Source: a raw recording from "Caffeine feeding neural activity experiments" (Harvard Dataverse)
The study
Five starved, tethered adult female Drosophila were imaged in 4-min trials before, during and after drinking sucrose alone (one fly), or sucrose with 8 mg/ml (one) or 40 mg/ml caffeine (three). Pre-feeding trials and the sucrose fly are controls; trials of one fly are repeated measures.

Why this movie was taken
It is one whole post-feeding trial, starting 28.1 min after the start of the trial in which this fly was fed 40 mg/ml caffeine + 8 mg/ml sucrose. No feeding is scheduled here. Top left: two-photon cross-section of the cervical connective, dorsal up (inferred), axons as ellipses, paired giant fibres at the dorsal midline; pan-neuronal GCaMP6f green (calcium), tdTomato magenta (anatomy), not motion-corrected. Top right: motion-corrected GCaMP dF/F (black 0 or less, blue 40%, red 100%, orange 200%, yellow 300%, white 400% or more). F0 comes from this trial's dim frames, so baseline shifts between trials are hidden; residual motion can mimic signal, mainly at edges. Bottom: synchronised side view, head right, on an air-supported ball; averaging blurs legs and ball. 243 frames, 0.986 s each, 0-239.5 s; 0.48 µm/px across, about 0.5 vertically (inferred).

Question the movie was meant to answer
Does activity in connective axons change during this trial, where and when, and does it relate to visible behaviour?

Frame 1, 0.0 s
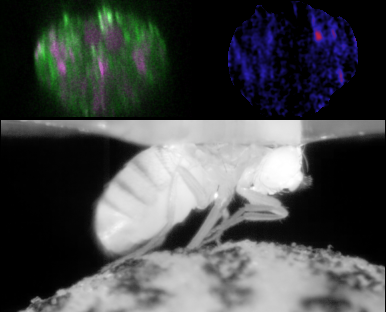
The cervical connective is the fly's neck nerve: descending axons carry commands from the brain to motor circuits in the ventral nerve cord, and ascending axons return signals about posture and movement. Spikes open voltage-gated calcium channels, so GCaMP brightens in active axons, while tdTomato marks structure. The paired giant fibres, descending neurons for escape, stand out as two broad dorsal profiles with strong tdTomato relative to GCaMP.

The trial asks whether ingested caffeine alters this traffic. In other work, caffeine promotes wakefulness in flies through dopamine, perhaps by inhibiting phosphodiesterases or by opening ryanodine-receptor calcium stores (PMC4751479). A calcium rise here could therefore reflect spiking or a more direct drug effect.

At the start, the connective is mostly quiet relative to this trial's own dim frames, with patchy low dF/F. A few small sites on one side exceed 40%: one beside the lateral margin of a giant fibre, others farther lateral. They may be individually active axons, though residual motion is possible. The giant fibres themselves show no clear rise. The fly stands with its forelegs sharply bent beneath its head and their feet trailing back to the ball, like its other legs, so this looks like a resting stance; one frame cannot show whether it moves.

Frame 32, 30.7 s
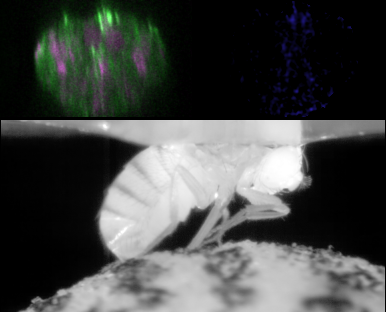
The lateral axons on both sides of the connective become active as a group and then fall silent, but their activity lags abdominal posture by seconds. With the abdomen curled to the ball (3-5 s), a weak midline and ventral rise is followed by sites along the lateral margins at about 60%, which fade without a lift. The abdomen lifts at 10.9 s and is fully extended through 14.8 s, yet the axons stay below about 50%. Discrete sites on both sides brighten only from 16.8 s, as the abdomen dips and lifts in smaller strokes, and the site beside one giant fibre reaches about 170% by 22.8 s. At 25.7 s dorsolateral territories on both sides exceed 100%. By 29.7 s the abdomen is curled to the ball and almost all the signal is gone.

GCaMP6f follows calcium within about a second, so this delay of several seconds is not sensor lag and probably reflects growing firing or recruitment; extension alone does not set it. These could be descending commands to abdominal motor circuits or ascending feedback from muscle tension. Abdominal movement could also shift the connective out of plane, and the faint midline signal at 30.7 s keeps that possible.

The giant fibres show no clear rise, and the forelegs keep their bent stance.

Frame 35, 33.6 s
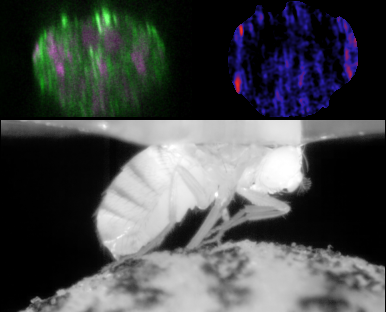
Axons along both lateral margins of the connective become active again, together with a weaker, diffuse rise through the midline and ventral tracts. At 31.7 s only a faint midline signal has grown. By 32.7 s the lateral margins brighten on both sides, and by 33.6 s small sites there reach roughly 100%. GCaMP also brightens at these margins in the raw image without an obvious matching tdTomato increase, which favours calcium. The connective shifts slightly over the same interval, though, so edge motion may contribute.

The abdomen is still curled down near the ball, but it begins to uncurl slightly at 32.7 s, in the same frame as the lateral rise. This weakens a simple link between raised abdomen and activity: these axons may instead relate to the movement itself, as commands to abdominal muscles or as feedback from them. One-second sampling cannot tell which came first.

The giant fibres stay near baseline and the forelegs remain folded, so neither escape-pathway activity nor leg movement is evident.

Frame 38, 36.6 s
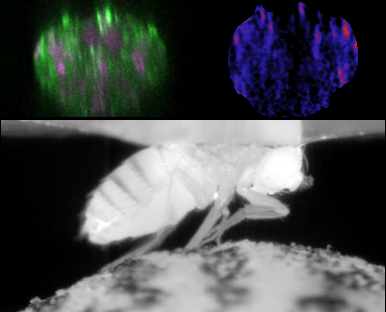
A small set of dorsal axons fires as the abdomen starts to uncurl, about a second before it swings clear, and a broader, weaker population becomes active after it has lifted. At 34.6 s the diffuse midline and ventral signal collapses while discrete dorsal sites brighten on both sides, to about 200%; a weaker site lies at the dorsal midline. The abdomen, edging open since 32.7 s, is still close to the ball then, and is clearly lifted by 35.6 s. The dorsal sites also more than double in raw GCaMP while tdTomato rises by only about a fifth, favouring calcium over edge motion.

This order suits descending commands for abdominal extension, but early muscle tension could drive ascending feedback before visible movement. By 36.6 s the dorsal sites have more than halved, consistent with a burst of about two seconds, while low dF/F spreads through both lateral halves with the abdomen held up. As at 11-15 s, full extension comes with only weak lateral activity, so transition and posture may recruit different axons, and posture recruits them only modestly.

The giant fibres remain near baseline and the forelegs stay folded.

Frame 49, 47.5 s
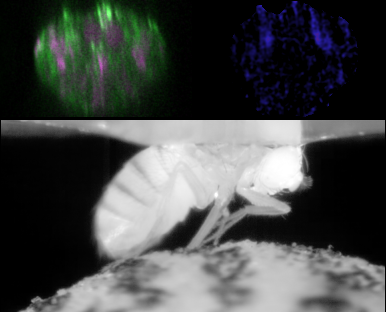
A second cycle resembles the one around 15-31 s: axon activity builds over several seconds while the abdomen is extended, then stops as it curls. At 38.6-40.6 s lateral-margin sites are active on both sides, and a site beside one giant fibre climbs to about 200% by 43.5 s, with its counterpart joining. At 42.6-43.5 s the dorsal pair that fired at 34.6 s fires again, to about 175%, now with the abdomen already extended and the bands active, so it is not reserved for uncurling. By 45.5 s paired bands flanking the giant fibres dominate while the margins fade. This inward shift takes seconds, far slower than axonal conduction, so it probably reflects successive recruitment, perhaps by a shared slow drive; a direct caffeine effect on calcium stores remains possible. The connective also moves about 2 µm dorsoventrally over 39-43 s, so edge sites need some caution.

The abdomen already draws in slightly by 43.5-45.5 s while activity is still strong, so these axons do not simply encode elevation. By 47.5 s it is close to the ball, with only faint activity left in the same bands. GCaMP6f decay could account for so quick a fall once firing stops, though a focal shift could add to it.

The giant fibres stay dim and the forelegs folded.

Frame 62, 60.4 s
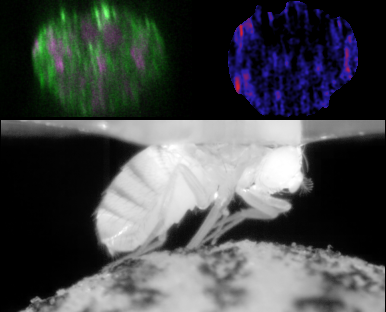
The connective axons stay mostly quiet for about 10 s while the abdomen remains curled near the ball, then become active together as the fly starts to move. From 49.5 to 56.4 s only faint, shifting signal appears, apart from the dorsal pair, which flickers to about 70-85% at 52.5 s with no lift following it. That separates this pair from uncurling still further. A weak, diffuse rise spreads by 58.4-59.4 s with the forelegs still in their held pose, and by 60.4 s both lateral margins reach about 70-95% with lower activity through ventral tracts.

In that frame the forelegs have shifted, the hind leg has moved relative to the abdomen, and the feathery arista on the antenna looks more spread. The abdomen has lifted only slightly. This is the first clear foreleg movement, so the lateral activity is not tied to abdominal extension alone; it may mix motor commands, leg feedback or general arousal. The earlier diffuse rise hints at preparation, but is weak. Raw GCaMP rises at the margins by about 50-90% with tdTomato nearly unchanged, favouring calcium, although the connective shifts by less than a micrometre and may add to the edge signal.

The giant fibres remain near baseline, giving no sign of an escape command.

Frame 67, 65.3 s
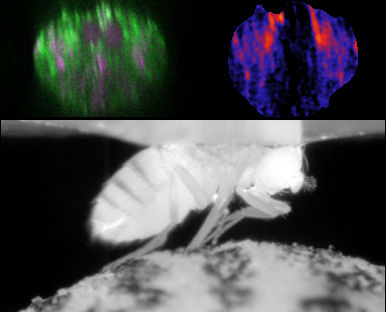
Another abdominal extension recruits connective axons on both sides, again ending in paired bands beside the giant fibres. The lateral-margin activity seen at 60.4 s persists as the abdomen lifts at 62.3 s and fades only gradually, while the midline and ventral signal weakens. Discrete sites flanking the giant fibres reach about 85-115% at 63.3 s, hold or dip slightly at 64.3 s, then strengthen to about 140% and spread by 65.3 s with the abdomen raised.

These bands follow the lift, which fits ascending feedback, or a sustained drive, better than a triggering command. They are a different group from the dorsal pair that fired as uncurling began at 34.6 s; that pair stays near or below 50% here, so a lift does not require it. Raw GCaMP brightens beside the giant fibres without matching tdTomato, favouring calcium. Faint midline signal falls meanwhile, so uniform brightening is unlikely, though tissue shift could contribute.

The forelegs make one more small adjustment at the lift and then hold, so the leg movement I emphasised at 60.4 s did not develop and explains little of this activity. The giant fibres stay dark.

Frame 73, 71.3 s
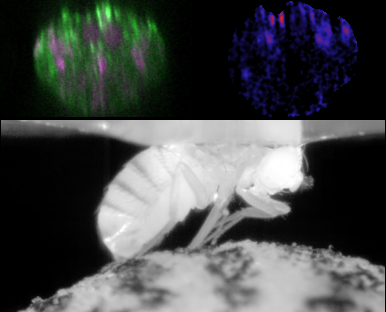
This cycle peaks and then winds down in stages as the abdomen curls, and the dorsal pair joins at the peak. With the abdomen extended and raised through 67.3 s, axons in the bands flanking the giant fibres climb to about 230-250%, strongest on one side. At 67.3-68.3 s the dorsal sites on both sides fire to about 200-230%, with a weaker one at the midline: the layout seen at 34.6 and 42.6 s, but now alongside strong bands and just as the abdomen starts to lower. They also brighten in raw GCaMP far more than in tdTomato. The bands, the dorsal sites and the broader lateral population then fade together. By 71.3 s, with the abdomen curled to the ball, only weak patches remain.

The decline takes three to four seconds, longer than GCaMP6f decay alone would probably need, so firing likely tapers with posture rather than stopping abruptly. Either graded feedback or a waning postural drive fits, though tissue shift could contribute. The arista protrudes furthest at 65-67 s, as the bands peak, and draws back as they fade, so the same state may reach the antenna.

The giant fibres stay dark and the forelegs folded, tying this episode to the abdomen and perhaps the antenna.

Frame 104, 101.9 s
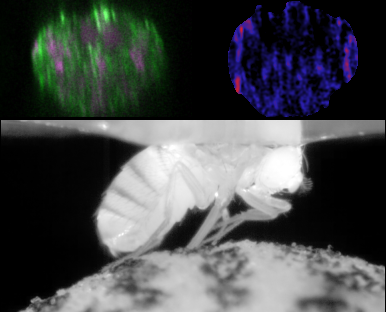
The abdomen's posture and the connective's activity come apart in this interval. The abdomen lifts again at 73.2 s, when both bands beside the giant fibres are weakly active, and that activity fades over about eight seconds while the abdomen stays raised, leaving only a trace in one territory at 81.2 s. From about 83 to 100 s the axons are nearly silent, although the abdomen drops and lifts again, is well extended at 95-97 s and is curled to the ball by 99 s. Only weak, mainly one-sided dorsolateral activity appears at 95-98 s. This rules out a simple posture signal: neither extension nor abdominal movement by itself keeps these axons firing, so the stronger episodes need some further drive.

By 101.9 s the abdomen is still low, both lateral margins reach about 65-90%, and ventral tracts show a diffuse rise. The arista is more spread and the forelegs have shifted slightly, much as at 60.4 s, suggesting a recurring state of movement or arousal separate from the bands beside the giant fibres. Raw GCaMP rises far more than tdTomato at the margins, but the connective has shifted by nearly a micrometre, so motion could produce part of the edge pattern. The giant fibres remain dark.

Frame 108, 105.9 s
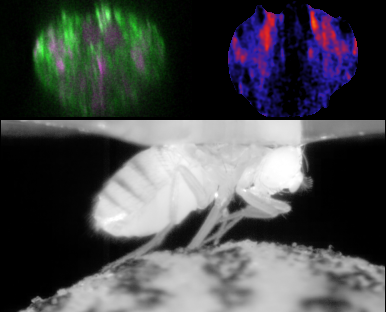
Another abdominal cycle begins, and the axons flanking the giant fibres become strongly active only after the abdomen has lifted. Lateral-margin activity persists at 102.9 s with the abdomen still low. At 103.9 s the abdomen is clearly raised, margin activity is weakening, and two small paired sites appear deeper in the connective. At 104.9 s the abdomen extends further while dF/F stays weak. By 105.9 s, with posture changing little, broad dorsolateral territories on both sides reach about 100-150%. Raw GCaMP brightens there without matching tdTomato or an obvious shift of the connective, favouring calcium.

Margin activity also preceded lifts near 33 and 60 s, so at 101.9 s I probably separated it too sharply from the abdominal cycle; it may be an early phase, though edge motion could contribute. The lifts near 73 and 94 s had no such margin phase and recruited little afterwards, so it may mark the start of a full episode rather than of any lift.

The delay after lifting suits feedback or a drive sustaining extension better than a trigger for the lift, and shows again that raised posture alone does not set activity. The giant fibres stay dark and the forelegs folded.

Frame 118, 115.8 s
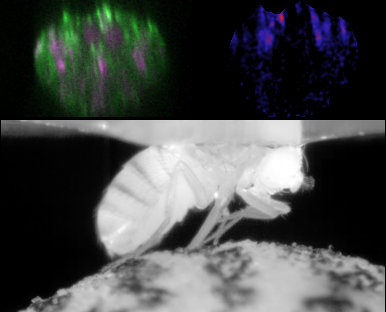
This cycle has two bursts of connective activity, the second just before the abdomen curls. By 107.9-108.9 s the abdomen reaches further out, yet axons on one side weaken while the opposite band beside a giant fibre stays near 110%. Activity is lower and more balanced at 110.8 s, then the previously weaker side leads at 112.8 s. At 112.8-113.8 s the dorsal pair fires on both sides, to about 100-150%, as the abdomen draws in, and both dorsolateral territories surge to about 150-165% by 113.8-114.8 s. By 115.8 s the abdomen is curled to the ball and only weak dorsal patches remain.

Activity therefore does not follow extension alone. The late burst could command the curl or report the muscle tension and cuticle strain that begin it. As near 68 s, the dorsal pair fires around the onset of lowering, having earlier fired around uncurling, so it may mark a switch rather than a direction. The alternating sides suggest partly independent left and right populations, and argue against a purely uniform focus shift or drug effect. The abrupt ending shows that the taper I described at 71.3 s is not fixed.

The giant fibres stay dark and the forelegs folded.

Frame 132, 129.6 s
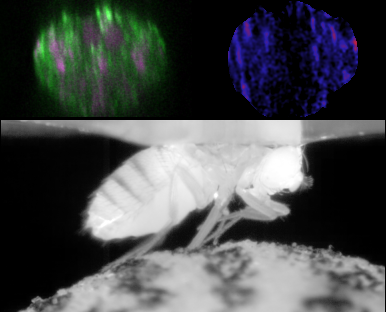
The connective stays nearly silent for several seconds while the abdomen is curled, then its axons reactivate just before the next lift. The last dorsal patches are gone by 117.8 s, and only faint midline signal remains through 122.7 s. At 124.7 s, with the abdomen still against the ball, a weak rise spreads through midline and ventral tracts and both lateral margins, which reach about 50-75% a second later. By 127.7 s the abdomen is lifting, its outline blurred by movement, and activity has moved into both lateral halves. At 129.6 s it is extended, with lateral and dorsolateral sites at only about 40-50%.

This repeats the margin-first order near 33, 60 and 102 s, supporting an early phase of the cycle: perhaps preparatory drive, or feedback from muscle tension before visible movement. The dorsal pair stays quiet, so it is not a necessary step before the lift. Midline tdTomato dims by several per cent as the abdomen lifts and midline dF/F falls, so that loss may be partly tissue displacement. The strong bands flanking the giant fibres have not returned, again showing that extension alone does not activate them fully. The giant fibres stay dark and the forelegs folded.

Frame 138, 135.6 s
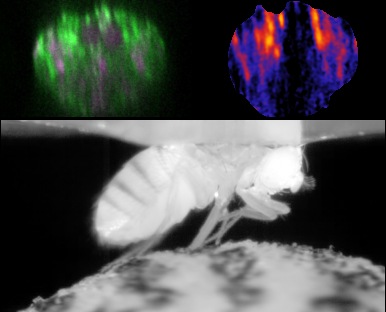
The cycle recruits the paired bands beside the giant fibres after all, so their absence at 129.6 s was a delay. At 130.6 s axons in the bands reach about 100%, and one side leads through 132.6 s. By 133.6 s both bands reach roughly 200% or more, and lateral populations join them.

The abdomen stays almost equally extended throughout this rise, so a simple position signal explains it poorly. A slowly building drive that ends in the curl fits better, though feedback from growing muscle tension could also ramp without visible movement. The abdomen begins drawing in at 134.6 s, blurred by movement, and is further in at 135.6 s while the bands remain strong. As at 113.8 s, high activity therefore spans the start of the curl. The arista again protrudes furthest as the bands peak, as near 66 s, so the drive or its feedback may extend to antennal muscles.

Raw GCaMP brightens in these bands while tdTomato and connective position change little, strongly favouring calcium. The lateral margins stay active alongside the bands, so the earlier inward shift is not obligatory. The giant fibres stay dark and the forelegs folded.

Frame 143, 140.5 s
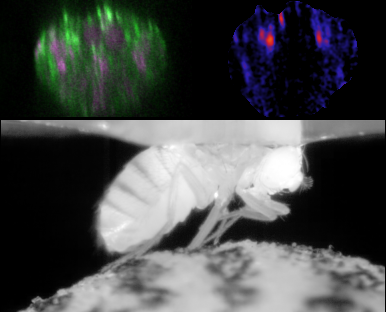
The cycle ends slowly: axons in the bands beside the giant fibres keep firing while the abdomen draws in, then most of the population falls quiet together. As the abdomen lowers in steps from 135.6 to 138.6 s, the bands stay near 200% at their strongest sites and the lateral tracts remain active. They weaken slightly at 139.5 s. By 140.5 s the broader signal has collapsed to paired dorsolateral sites and one beside the dorsal midline, although the abdomen has barely moved in that last second.

Posture alone therefore explains the drop poorly. A shared drive switching off, or abdominal muscle tension being released, fits better. Raw GCaMP dims while tdTomato persists, favouring falling calcium over a focus shift. The remaining sites were among the brightest, so they may simply be decaying from a higher level rather than still firing.

Activity outlasted the onset of the curl by several seconds, so my idea of a drive that builds until it triggers the curl is too simple. The giant fibres stay dark and the forelegs folded.

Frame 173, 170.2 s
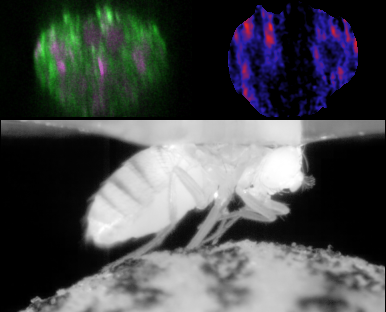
The bands beside the giant fibres fade slowly, and two more abdominal lifts follow with different axon patterns. At 145.5 s, with the abdomen curled to the ball, paired dorsolateral sites are still at about 60-80%. Five seconds greatly exceeds typical GCaMP6f decay, so the passive decay I suggested at 140.5 s is unlikely; these axons probably kept firing or fired again, and they dwindle only by about 151 s.

The abdomen is off the ball at 150.4 s and further extended at 155.4 s, yet activity is weak. The bands then pulse briefly, to about 70-115% between 156 and 161 s, while the abdomen dips and lifts, again showing that they do not simply encode extension. By 163-164 s they are silent.

At 165.3-166.3 s, with the abdomen lowered, the lateral margins reach about 75-95% and midline-ventral tracts join. At 167.3-168.2 s, with the abdomen still at the ball, the dorsal pair fires to about 150% on both sides. The abdomen starts to rise at 169.2 s and is extended by 170.2 s, with activity across both lateral halves. Margins, then dorsal pair, then lift repeats the order of 33-36 s, suggesting a preparatory sequence, although other lifts lacked the dorsal step. The giant fibres stay dark and the forelegs folded.

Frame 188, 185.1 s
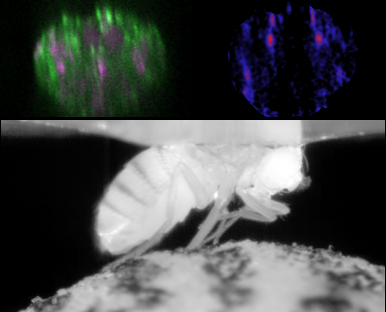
Axons beside the giant fibres are again recruited late, while the abdomen makes modest adjustments. Lateral-margin activity weakens by 172.2 s with the abdomen still extended. By 175.2 s, after it has drawn in, both bands reach about 150%; they dip, then rise again to about 150-180% by 177-178 s as activity spreads into neighbouring dorsolateral axons. The abdomen lifts at 179 s without a matching increase. Raw GCaMP brightens there with tdTomato largely unchanged, favouring calcium.

The broad population weakens by 180.1 s, and the bands flare once more at 181.1 s. One side stays high at 182.1 s as the abdomen lowers, and by 185.1 s only weak paired sites remain. The abdomen has lowered but has not curled fully to the ball, so a strong band episode can wind down without a completed curl. This weakens a curl command and leaves a drive to abdominal muscle tension, or feedback from it, as likelier.

The same paired sites were among the last active near 140-145 s, suggesting a distinct, longer-firing axon group. The giant fibres stay dark and the forelegs folded.

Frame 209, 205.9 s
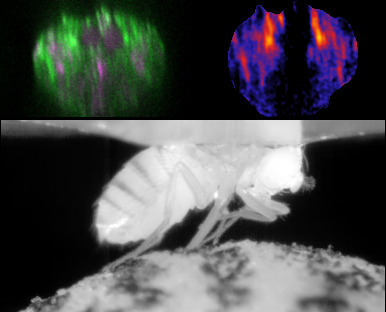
The dorsal pair fires in two strong bursts, and the bands beside the giant fibres build again afterwards. Band and dorsolateral activity of about 80-140% at 188-189 s is joined at 190.0 s by the dorsal pair, which reaches about 220-240% on both sides at 191.0 s with a weaker midline site. At 192.0 s these sites and both bands are active together as the abdomen lifts a little. The dorsal sites drop to about 60% at 194 s and burst again to about 200-220% at 195-196 s, now with the dorsolateral axons mostly quiet. Raw GCaMP there about doubles or triples while tdTomato rises far less, favouring calcium, though the sites lie near the edge.

The layout matches the bursts near 34, 43, 68, 113 and 167 s. The abdomen is off the ball throughout and neither fully extended nor curled, so uncurling is not required and the extension command I suggested at 34.6 s is less likely. These axons may carry another input, or report a small abdominal movement.

By 198.9 s they have faded and the paired sites beside the giant fibres return. The bands strengthen from 202.9 s as the abdomen drops close to the ball, and exceed 200% by 205.9 s as it partly rises. Band growth through lowering again favours a growing drive or muscle-tension feedback over position. The giant fibres stay dark and the forelegs folded.

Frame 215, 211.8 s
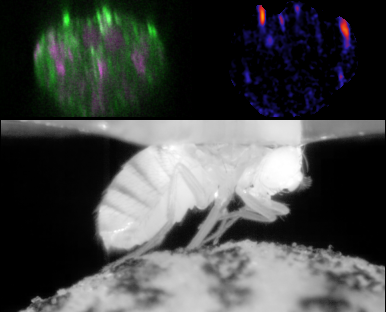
The band activity winds down while the abdomen stays low but short of a full curl, and then the small dorsal axon group fires on its own. Lateral axons weaken first, by 206.8 s, while the bands beside the giant fibres stay near 140-190% through 208.8 s. They then fade, one side outlasting the other, and are nearly silent by 211.8 s. As near 185 s, the bands end without a full curl.

At 211.8 s one dorsal site on each side jumps to about 150-200%, with weaker midline activity. Raw GCaMP brightens sharply while tdTomato rises much less and connective position barely changes, favouring calcium. This recurrence supports a reproducible group. It has fired with the bands strong (68 s), rising (43 and 113 s) or quiet (34.6, 196.0 and now), so it appears to follow its own input rather than to be gated by them.

The arista, which protruded while the bands were strong, has drawn back by the same frame. Because it also protruded during the band peaks near 66 and 134 s, this retraction more likely accompanies the end of band activity than the dorsal burst. The giant fibres stay dark and the forelegs folded.

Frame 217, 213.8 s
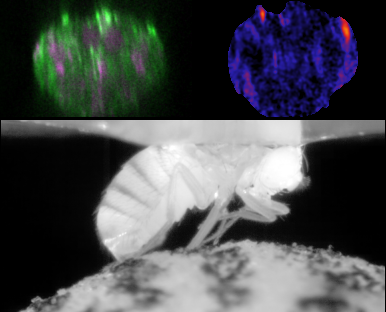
The small dorsal axon group stays active as the abdomen lowers, and a broad, weak rise begins beneath it. At 212.8 s both dorsal sites are still near 190% while the abdominal tip descends, and faint activity appears along the lateral margins. By 213.8 s the tip has reached the ball, one dorsal site has shrunk and the other remains strong, and low dF/F extends through both lateral halves and the midline, at about 50% along the margins.

This burst therefore precedes a curl, whereas at 34.6 and 167 s it preceded uncurling, so it does not specify direction. It may relate to a switch in abdominal drive, or to input unrelated to posture. Its overlap with rising lateral activity again shows that the groups do not exclude one another.

The margin signal resembles the early phase of previous cycles, and raw GCaMP rises there by about half with tdTomato up by under a tenth, favouring calcium; the motion-corrected outline also changes, so tissue shift may contribute. The giant fibres show no clear discrete rise and the forelegs stay folded.

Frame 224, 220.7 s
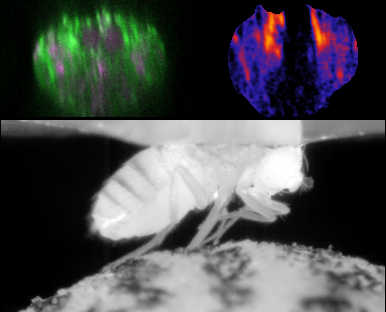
A new cycle runs the full sequence from lateral margins, through the dorsal pair, to the bands beside the giant fibres. At 214.8-215.7 s, with the abdomen still curled to the ball, axons along both lateral margins reach about 80-110%, while the dorsal sites dip to about 60-120%. At 216.7 s the dorsal sites burst again to about 200-220%, just as the abdomen starts to swing up, its outline blurred. By 217.7 s it is extended, the dorsal sites are still near 170-180%, and lateral tracts remain active. The bands strengthen through 219.7 s and exceed 200% by 220.7 s, as the dorsal sites fade and the abdomen draws in slightly.

Margins, dorsal pair and lift follow in the same order as near 33-36 and 165-170 s, which fits preparatory drive or feedback from early muscle tension. The later band rise without further extension argues against a simple position signal, and suggests a separate, slower-building population. Raw GCaMP brightens in all three groups far more than tdTomato, favouring calcium, although the connective shifts by under a micrometre during the margin phase; midline dF/F falls afterwards, which may partly be tissue shift.

The giant fibres stay dark and the forelegs folded.

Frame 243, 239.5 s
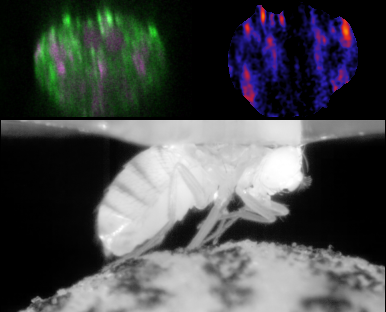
The bands beside the giant fibres give way only slowly, and the small dorsal axon group then returns. The bands peak at about 240-255% at 222.7 s with the abdomen extended, and stay above 200% at 223.7 s as it drops towards the ball. They weaken on one side by 226.6 s with the abdomen partly raised again, flare at 229.6 s, mainly on the other side, flare once more to about 175-195% at 234.6 s, then fade to paired sites by 236.5 s, while the abdomen makes smaller strokes. Band firing thus outlasts lowering and waxes and wanes through repeated strokes, favouring a fluctuating drive or muscle-tension feedback over position.

The dorsal pair rises from 237.5 s and reaches about 200% on both sides at 238.5 s, before the abdominal tip comes down to the ball at 239.5 s. Raw GCaMP more than doubles there while tdTomato rises by under a third, favouring calcium. The arista, which protruded with the band peak at 222.7 s, is drawn back as the bands weaken, so an antennal link belongs more plausibly to the bands.

Across the trial, axon groups follow recurring but loosely timed abdominal cycles while the giant fibres stay dark. This trial alone cannot attribute the cycles to caffeine.

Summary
The cervical connective carries descending commands and ascending feedback between brain and ventral nerve cord. Here its axons were repeatedly active while the fly stood and raised and lowered its abdomen at irregular intervals, from a few seconds to about 27 s. Lateral-margin axons became active two to four seconds before six of the lifts (32.7, 60.4, 101.9, 124.7, 165.3, 214.8 s); lifts without a clear margin phase (73, 94 s) recruited little. Axons beside the giant fibres followed about six seconds later, exceeding about 200% in the strongest episodes (67, 133.6, 205.9, 222.7 s). Early episodes ended with a curl (29.7, 47.5, 115.8 s), later ones also without one (185, 211.8 s). A small dorsal pair fired briefly at 34.6, 42.6, 67-70, 113, 167, 191, 195-196, 212-218 and 238.5 s.

Because the bands grew while posture was nearly fixed or lowering, and outlasted lowering, a fluctuating motor drive or muscle-tension feedback explains them better than position. The giant fibres showed no clear rise, although isolated spikes could escape detection. The forelegs stayed bent on the ball apart from small adjustments.

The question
Connective activity clearly changes in recurring episodes, at the margins, beside the giant fibres and at the dorsal sites. It relates to abdominal movement only loosely: bands correlate weakly with extension (r about 0.3-0.4, lagging about 2 s), axons were nearly silent with the abdomen raised at 95-97 s, and active with it lowered at 145.5 s. Bands correlate better with protrusion of the arista (r = 0.64). Raw GCaMP rose far more than tdTomato in all three groups, supporting calcium; margin events often coincided with submicrometre shifts and are somewhat less secure. Two post-feeding trials of the sucrose fly show similar overall dF/F, but there it partly tracks walking (r about 0.4-0.55 with ball motion, against 0 here), and bands beside the giant fibres are not evident. With one fly per condition and F0 reset each trial, this cannot attribute the cycles to caffeine, nor separate command from feedback.

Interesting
1. Successive recruitment from margins to bands over seconds may reflect separate preparatory and sustained populations sharing a slow drive. I am fairly sure of the order, less of the cause. Faster imaging of identified descending or ascending lines, with abdominal nerves cut, would separate command from feedback.

2. The dorsal pair fires whether the bands are weak or strong, often within a second or two of the abdomen changing direction, up (34.6, 167, 216.7 s) or down (68, 113, 238.5 s). It may mark a switch of motor state, but it also fired weakly at 52.5 s without a lift. Its recurrence is secure; its function is not. Silencing candidate axons would test it.

3. Abdominal cycling with still legs and a moving antenna could reflect ventilation, gut distension, egg-laying-like behaviour or a drug-altered motor state. My confidence in any one is low. Comparing caffeine and sucrose flies, with respiration and crop volume measured, would help; activity persisting with the abdomen restrained would favour a central drive.

